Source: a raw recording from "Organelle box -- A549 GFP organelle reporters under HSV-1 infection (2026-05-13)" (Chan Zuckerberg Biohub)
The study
The archive films live A549 human lung adenocarcinoma cells, each well carrying one GFP-tagged organelle marker, uninfected or given mCherry-tagged herpes simplex virus 1 (HSV-1) at MOI 3, on a spinning-disk confocal.

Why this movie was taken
It is one of 15 infected fields from well B5 with the RPL36 marker; 8 uninfected fields come from well A5. It was not chosen for what it shows and may be uneventful. Four panels show one field: top left, GFP-RPL36 (ribosome marker), maximum projection that may not span the cells' whole depth; top right, label-free phase, one plane; bottom left, viral mCherry, which fills infected cells, one plane; bottom right, Hoechst (DNA), one plane. Eight frames, at 0, 3, 6, 9, 12, 15, 18 and 21 h after virus addition; 0.352 µm per pixel. Cells can move, divide or detach unseen between frames. Fluorescence is reduced in size and shown at gamma 0.7 with fixed contrast; the brightest parts can saturate. Bleaching, drift and focus are uncorrected. Fields of one well may overlap and are not independent replicates.

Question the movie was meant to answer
What, if anything, changes in the ribosome marker, viral signal, DNA stain and cell shape over 21 h after virus addition, and in which cells?

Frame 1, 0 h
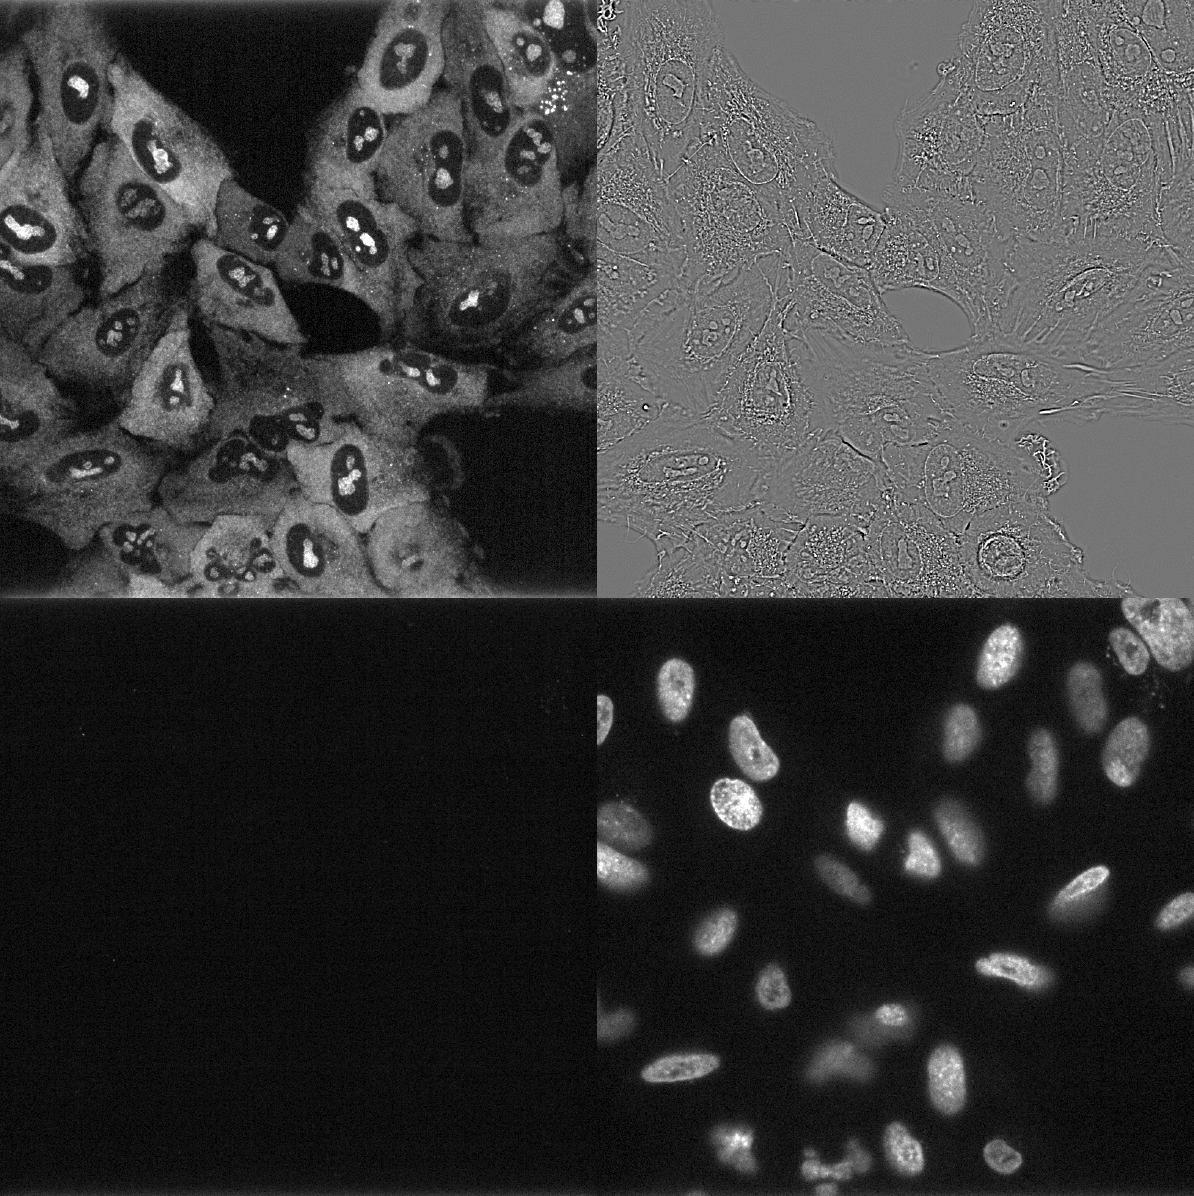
These A549 cells make GFP-RPL36, a large-subunit ribosomal protein, and the marker follows the normal assembly route. The protein is translated in the cytoplasm, imported into the nucleus and built onto rRNA in nucleoli, and new 60S subunits then leave through nuclear pores. Accordingly, GFP fills the cytoplasm, where mature ribosomes work, and is brightest in compact, often lobed nucleoli, while the surrounding nucleoplasm stays dark. This pattern fits active ribosome production, though one image cannot measure its rate.

HSV-1 has no ribosomes. From other work, it delivers its DNA into the nucleus, uses host RNA polymerase II, degrades many host mRNAs and has its own messages translated by the cell. The experiment asks whether ribosome distribution and nucleoli change as the virus takes over.

No cell shows mCherry above background, as expected before viral genes have had time to be expressed; this does not tell us which cells virus has reached. The cells are spread and adherent, in an incomplete sheet with open gaps, and most nuclei are smooth ovals with textured chromatin. A few cells near the lower edge already have lobed or fragmented nuclei with several nucleolar bodies, as in daughters re-forming nuclei after mitosis or after a faulty division. Uninfected cells of the control well show such nuclei too, so the shape by itself is not a sign of infection.

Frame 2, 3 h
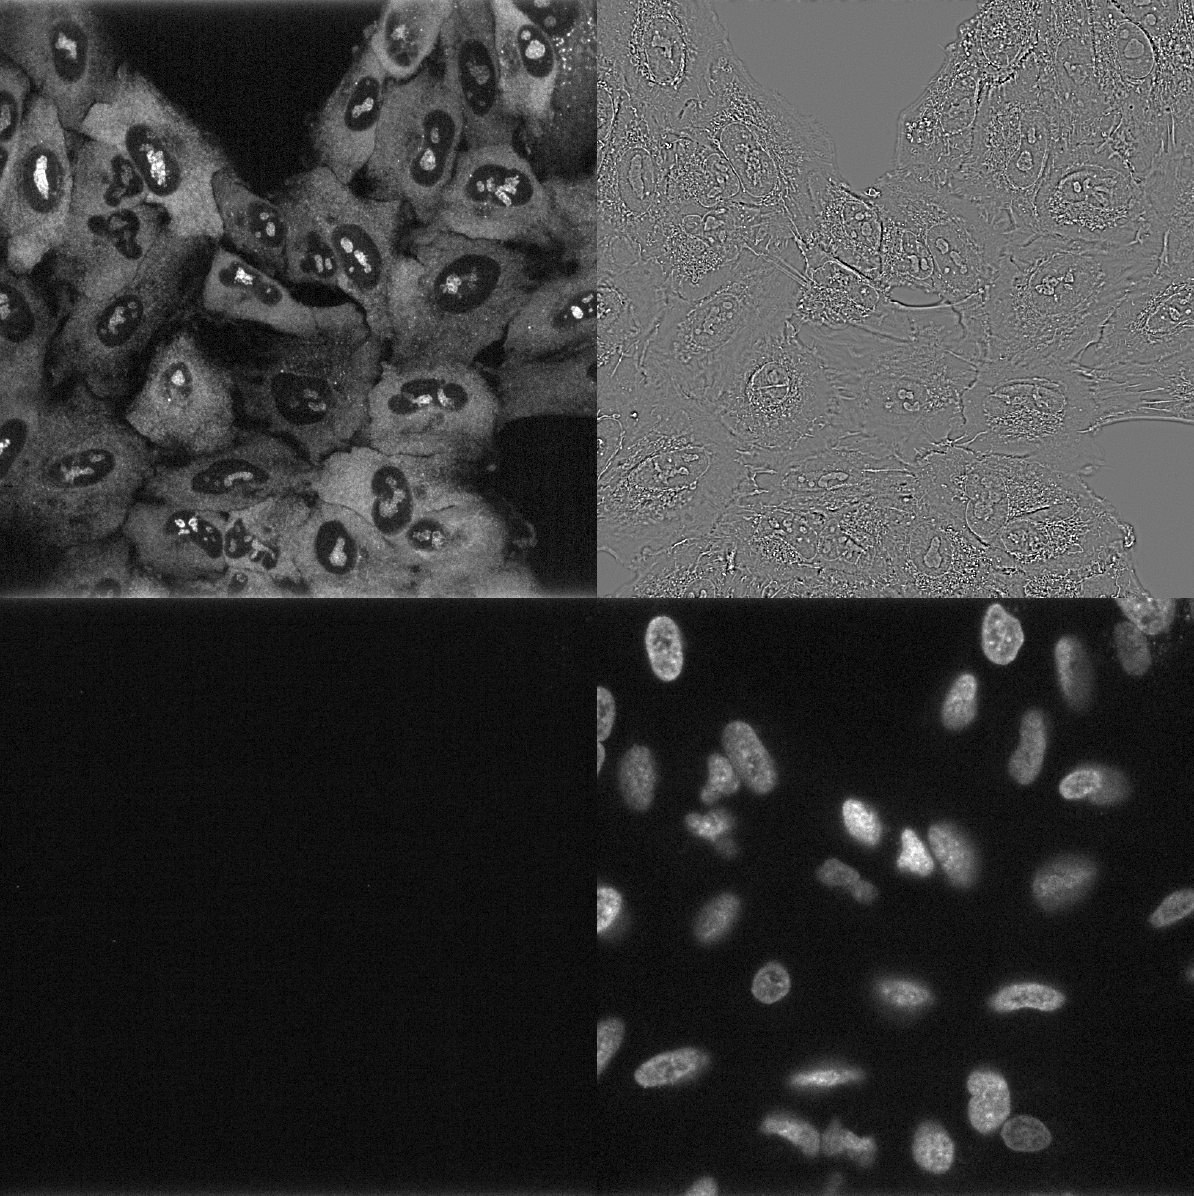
Most cells still behave like an uninfected, growing sheet. One cell in the upper left probably divided: at 0 h its rounded nucleus had bright, granular chromatin and faint nucleoli, as in prophase, and now two smaller, irregular nuclei lie in its place with nucleolar RPL36 in both. In other cells, nucleoli come apart as rRNA transcription stops in mitosis and re-form in early G1.

Near the lower edge, two neighbouring lobed nuclei have become smooth ovals with compact nucleoli, as expected of recent daughters, while two others beside the edge stay irregular. Cells have also spread into the central gap, leaving only a slit, and cover about 88% of the field, up from 83%; the uninfected cells spread in the same way.

RPL36 still fills the cytoplasm and nucleoli, and no cell shows mCherry. One cell near the upper edge, right of the large gap, stands apart: its nucleoplasm has turned from dark to mottled and its nucleolus is less sharply bounded. It has also drawn together, so cytoplasm above the nucleus may add to the signal. Early nuclear change from infection is possible, but virus may have entered any of these cells, because reporter protein is still below detection.

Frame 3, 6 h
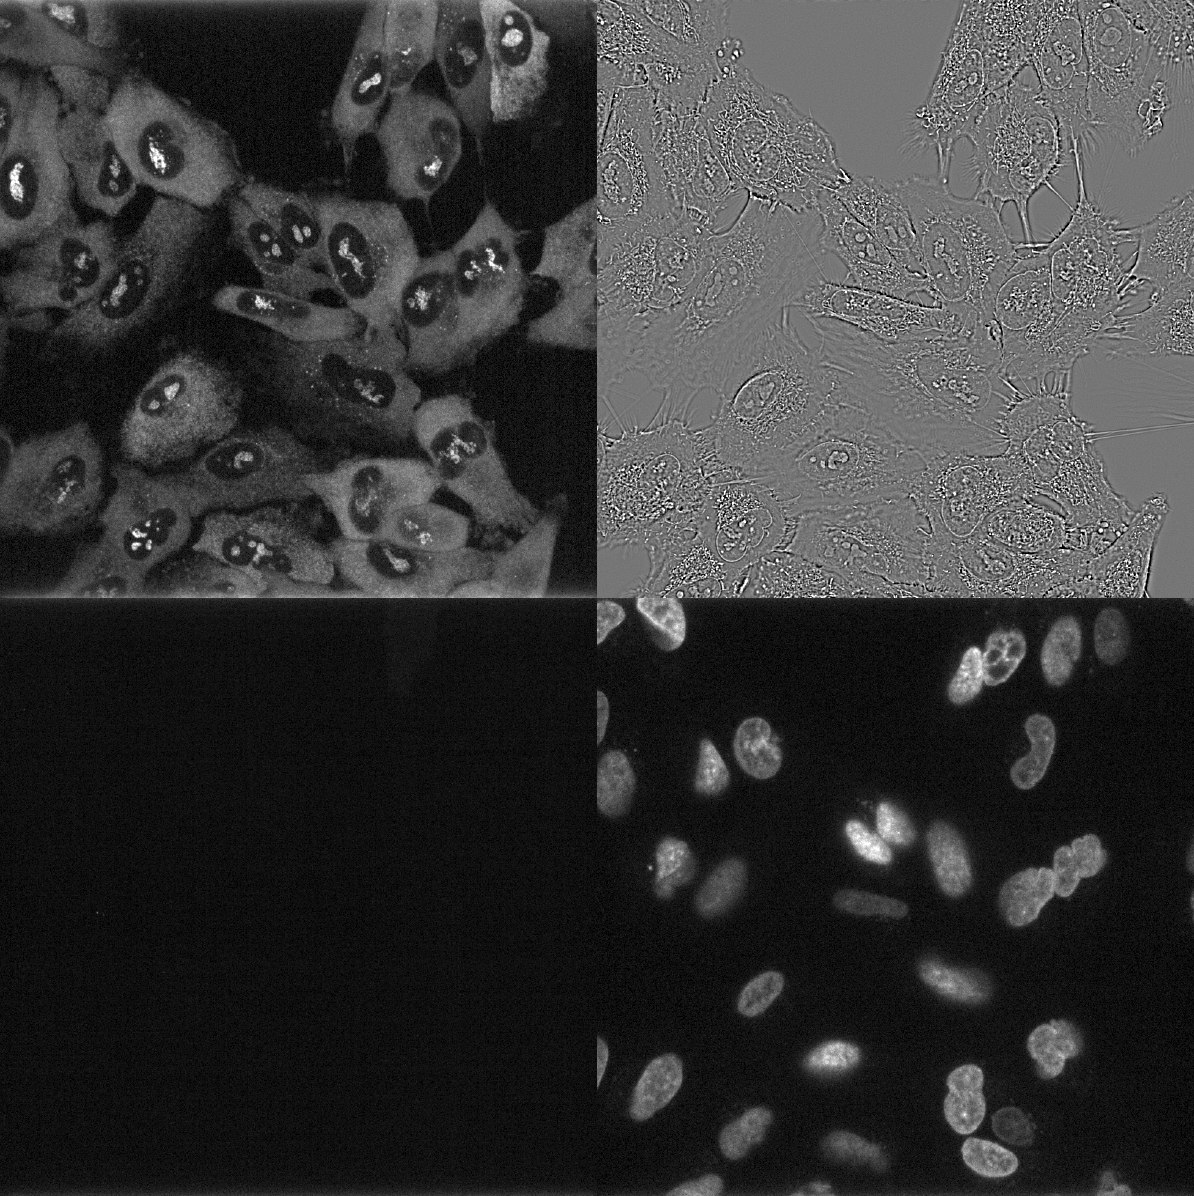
The first cell has visibly entered productive infection. Near the upper edge, right of the large gap, one elongated cell now shows faint mCherry, so viral genes are being expressed and translated on its ribosomes. Its nucleus, the mottled oval seen there at 3 h, has Hoechst-stained DNA pushed into a rim and thin strands around dark voids. In other HSV-1 work, growing viral replication compartments displace host chromatin toward the nuclear edge this way (PMC5378911); here that is an inference, as no compartment marker is present. RPL36 in its nucleolus has shrunk to a small patch, and the nucleus hardly stands out from the cytoplasm, suggesting disturbed 60S assembly or altered RPL36 localisation, although the cell's thickness may add to this.

No other cell has detectable mCherry, and most keep bright nucleoli. Yet the sheet is loosening: cells have pulled apart, leaving thin strands between them, and several nuclei on the right have become lobed. Cells now cover about 76% of the field, down from 88%, whereas the uninfected cells hold or extend their cover over the same hours. That argues against ordinary motility and for an early effect of infection on adhesion or contraction in cells still below reporter detection, although the control is a different well.

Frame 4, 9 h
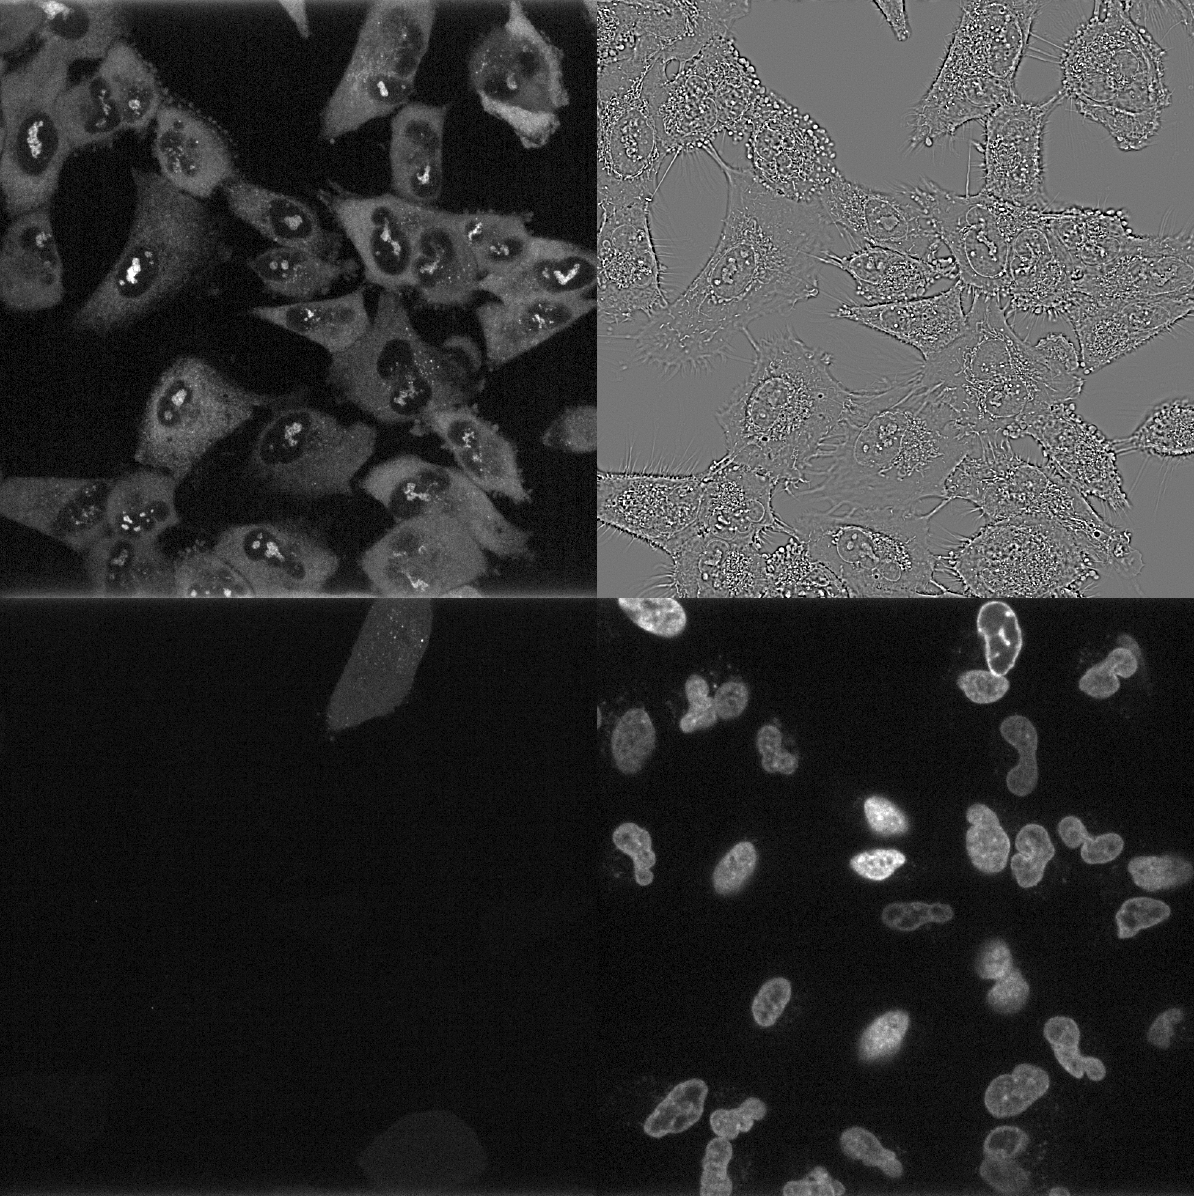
HSV-1 is now well advanced in its first host cell. mCherry has brightened throughout the elongated cell at the upper edge, and its nuclear DNA has thinned to a bright rim with a few clumps, consistent with replication compartments merging and pressing chromatin outward. RPL36 there is reduced to specks, with no compact nucleolus. At 6 h a boundary separated this cell from a mCherry-negative neighbour; now the neighbour's nucleus, with a compact nucleolus and ordinary chromatin, lies within the same mCherry outline. Cell fusion is the likeliest explanation, though overlap is possible.

A second, faint mCherry outline near the lower edge also holds two nuclei where two cells lay at 6 h, one of them hollowed, with broken-up nucleoli. Three more cells, at lower left, centre and right, are at the detection limit, and their chromatin already shows voids or a rim.

Elsewhere, cells retract further, to about 62% cover, while uninfected fields keep filling. Several mCherry-negative cells along the upper-left group bleb, and in one the nucleolus has come apart into fragments. Many other negative nuclei are lobed yet keep bright nucleoli. Retraction of this kind is absent from the uninfected well, so infection below reporter detection is the best guess.

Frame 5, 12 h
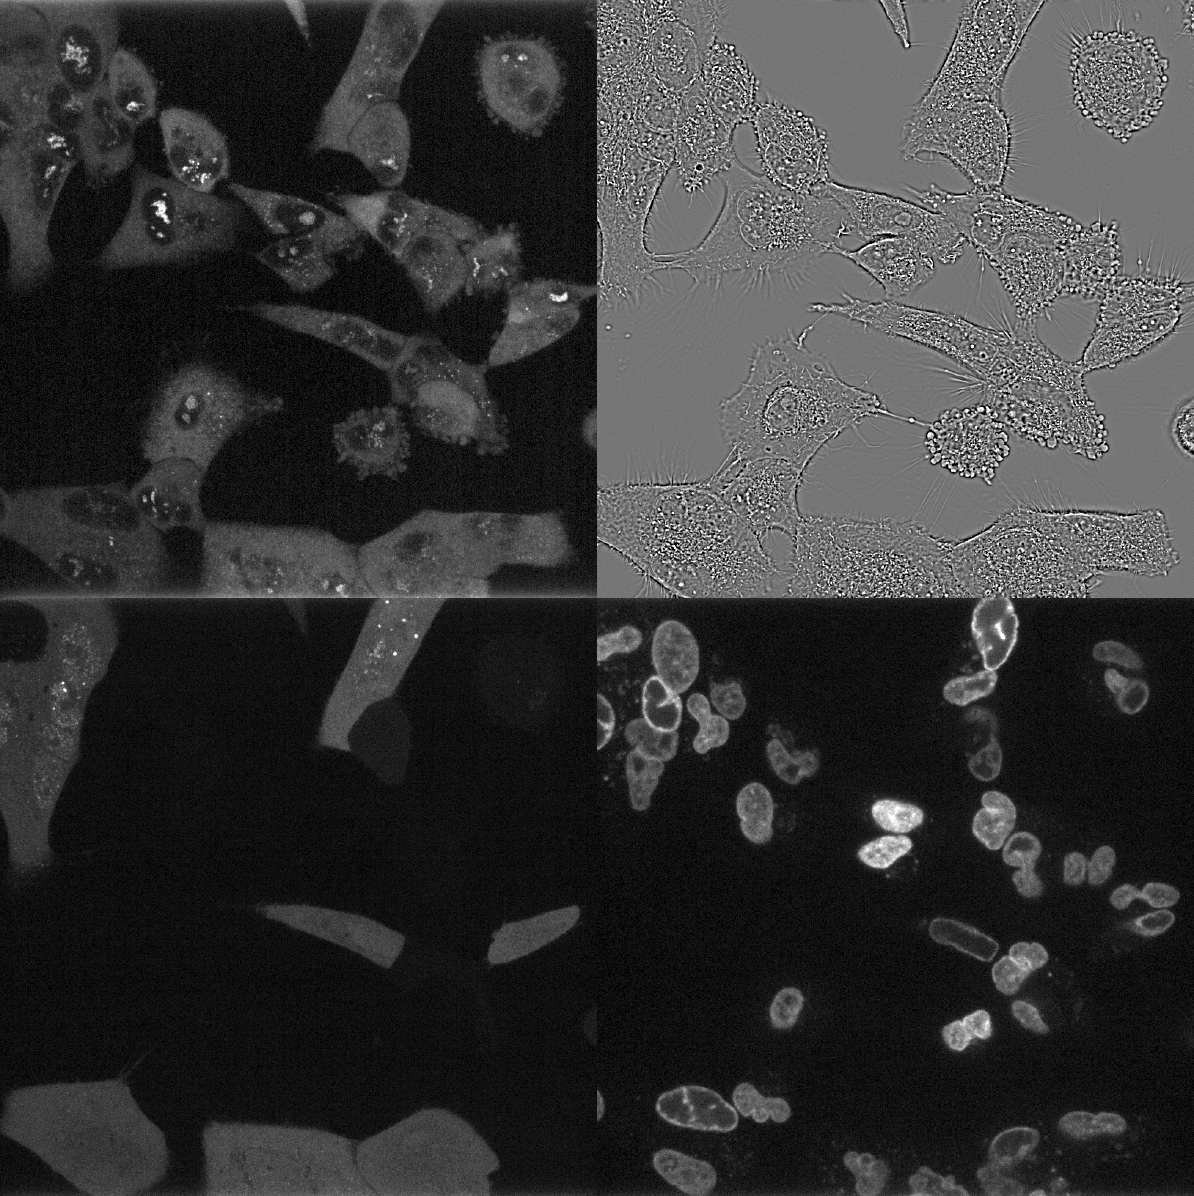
HSV-1 gene expression is now detectable in many cells: the large outline at upper left, two spindle-shaped cells and the large cells along the lower edge. At MOI 3 most cells should have received virus at the start, so this is probably uneven progress, which other single-cell work also finds (PMC6570482), as well as any spread. In several, replication probably preceded obvious mCherry: the central spindle cell and lower-left cell had chromatin voids at 9 h, and now show rimmed nuclei with brighter mCherry. Their RPL36-rich nucleoli are small or faint. Across the field the nucleoplasm has risen to about 0.6 of the neighbouring cytoplasm, against about 0.35 in uninfected cells, though the lower-left nucleus stays dark.

In the first infected cell, the second nucleus has lost its bright nucleolus and gained a chromatin void, favouring shared cytoplasm; the neighbour below is now faintly positive. The lower-left outline has also taken in the nucleus of an adjoining cell, and the upper-left one encloses several nuclei, some hollowed, another with ordinary chromatin and a bright nucleolus, probably from cell fusion.

Strongly positive cells mostly stay flat, whereas several faint or negative cells round up and bleb, so rounding does not track reporter level. Beside the upper-left group, one still-negative cell has a fragmented nucleolus and its first chromatin void.

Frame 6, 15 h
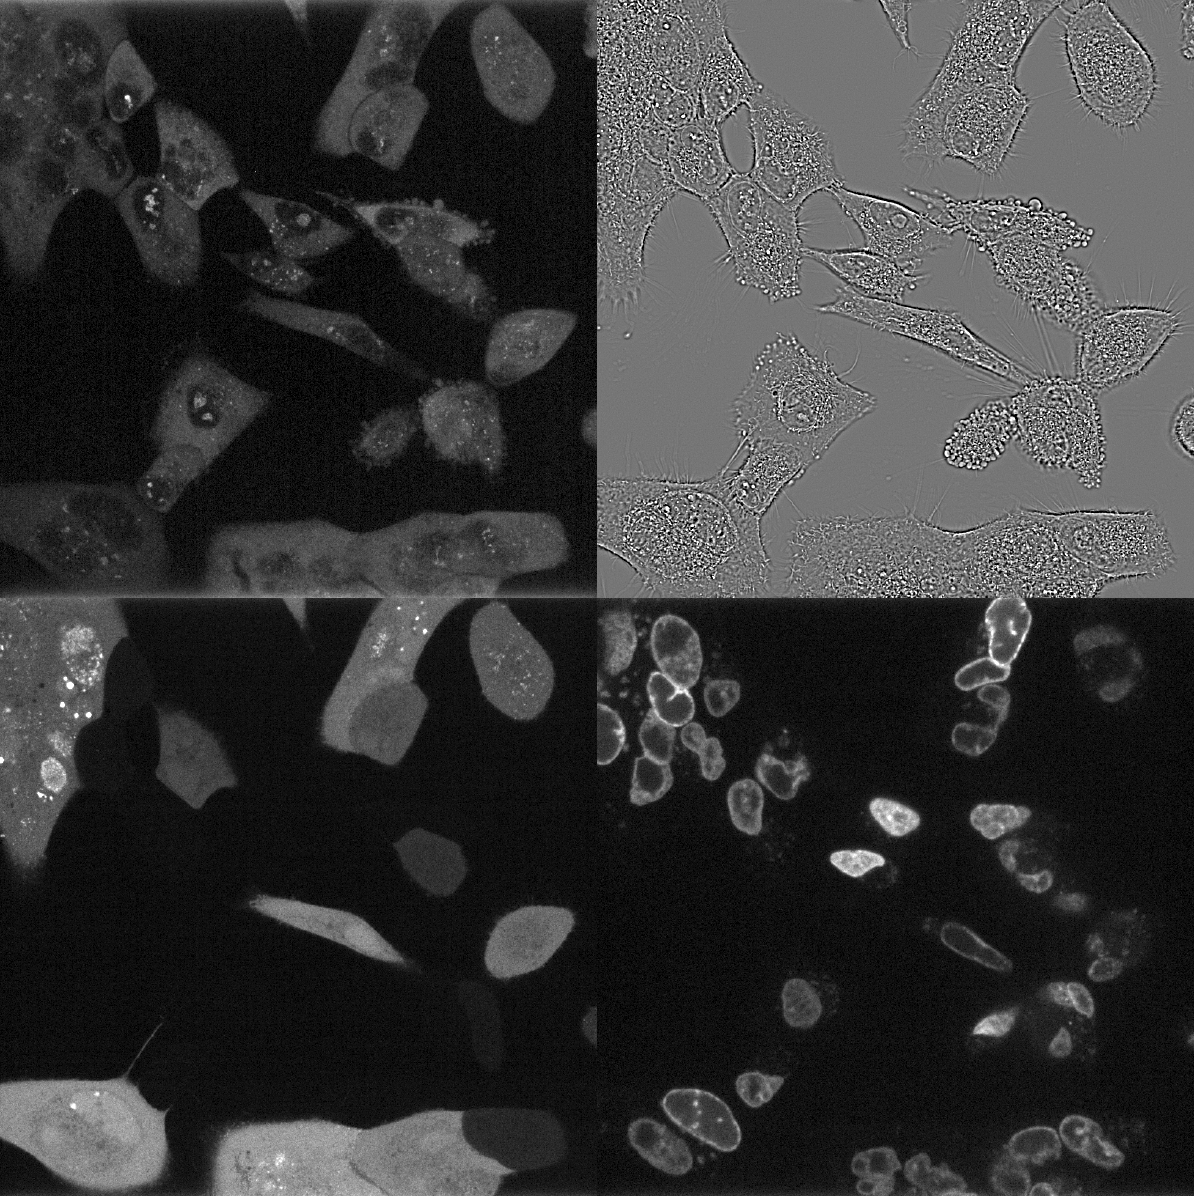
HSV-1 expression is intensifying in cells already infected and becoming visible in new ones. mCherry brightens in every large positive cell, and appears clearly in the cell beside the upper-left group, a central cell and the upper-right cell. The first of these had a fragmented nucleolus and lobed nucleus before any mCherry; now the fragments have faded to faint specks and its chromatin has opened around a large void. The order is not fixed, however: the cell above the small hole at upper left is just above background in mCherry yet still has a compact, bright nucleolus.

In the upper-left multinucleate outline, the nucleus that had ordinary chromatin and a bright nucleolus at 12 h now has a chromatin rim and only small RPL36 foci, as expected if nuclei share infected cytoplasm. The right-hand spindle cell and its mCherry-negative neighbour have become one mCherry-filled oval, probably another fusion. In the upper-left outline mCherry also gathers in granular patches over nuclei and in round cytoplasmic bodies; these may be viral protein assemblies or aggregates, but their identity is unknown.

The upper-right cell, blebbed at 12 h, has become a smooth oval, so blebbing there was reversible rather than death, perhaps a contractile phase early in infection. Several cells with little or no mCherry still keep bright nucleoli.

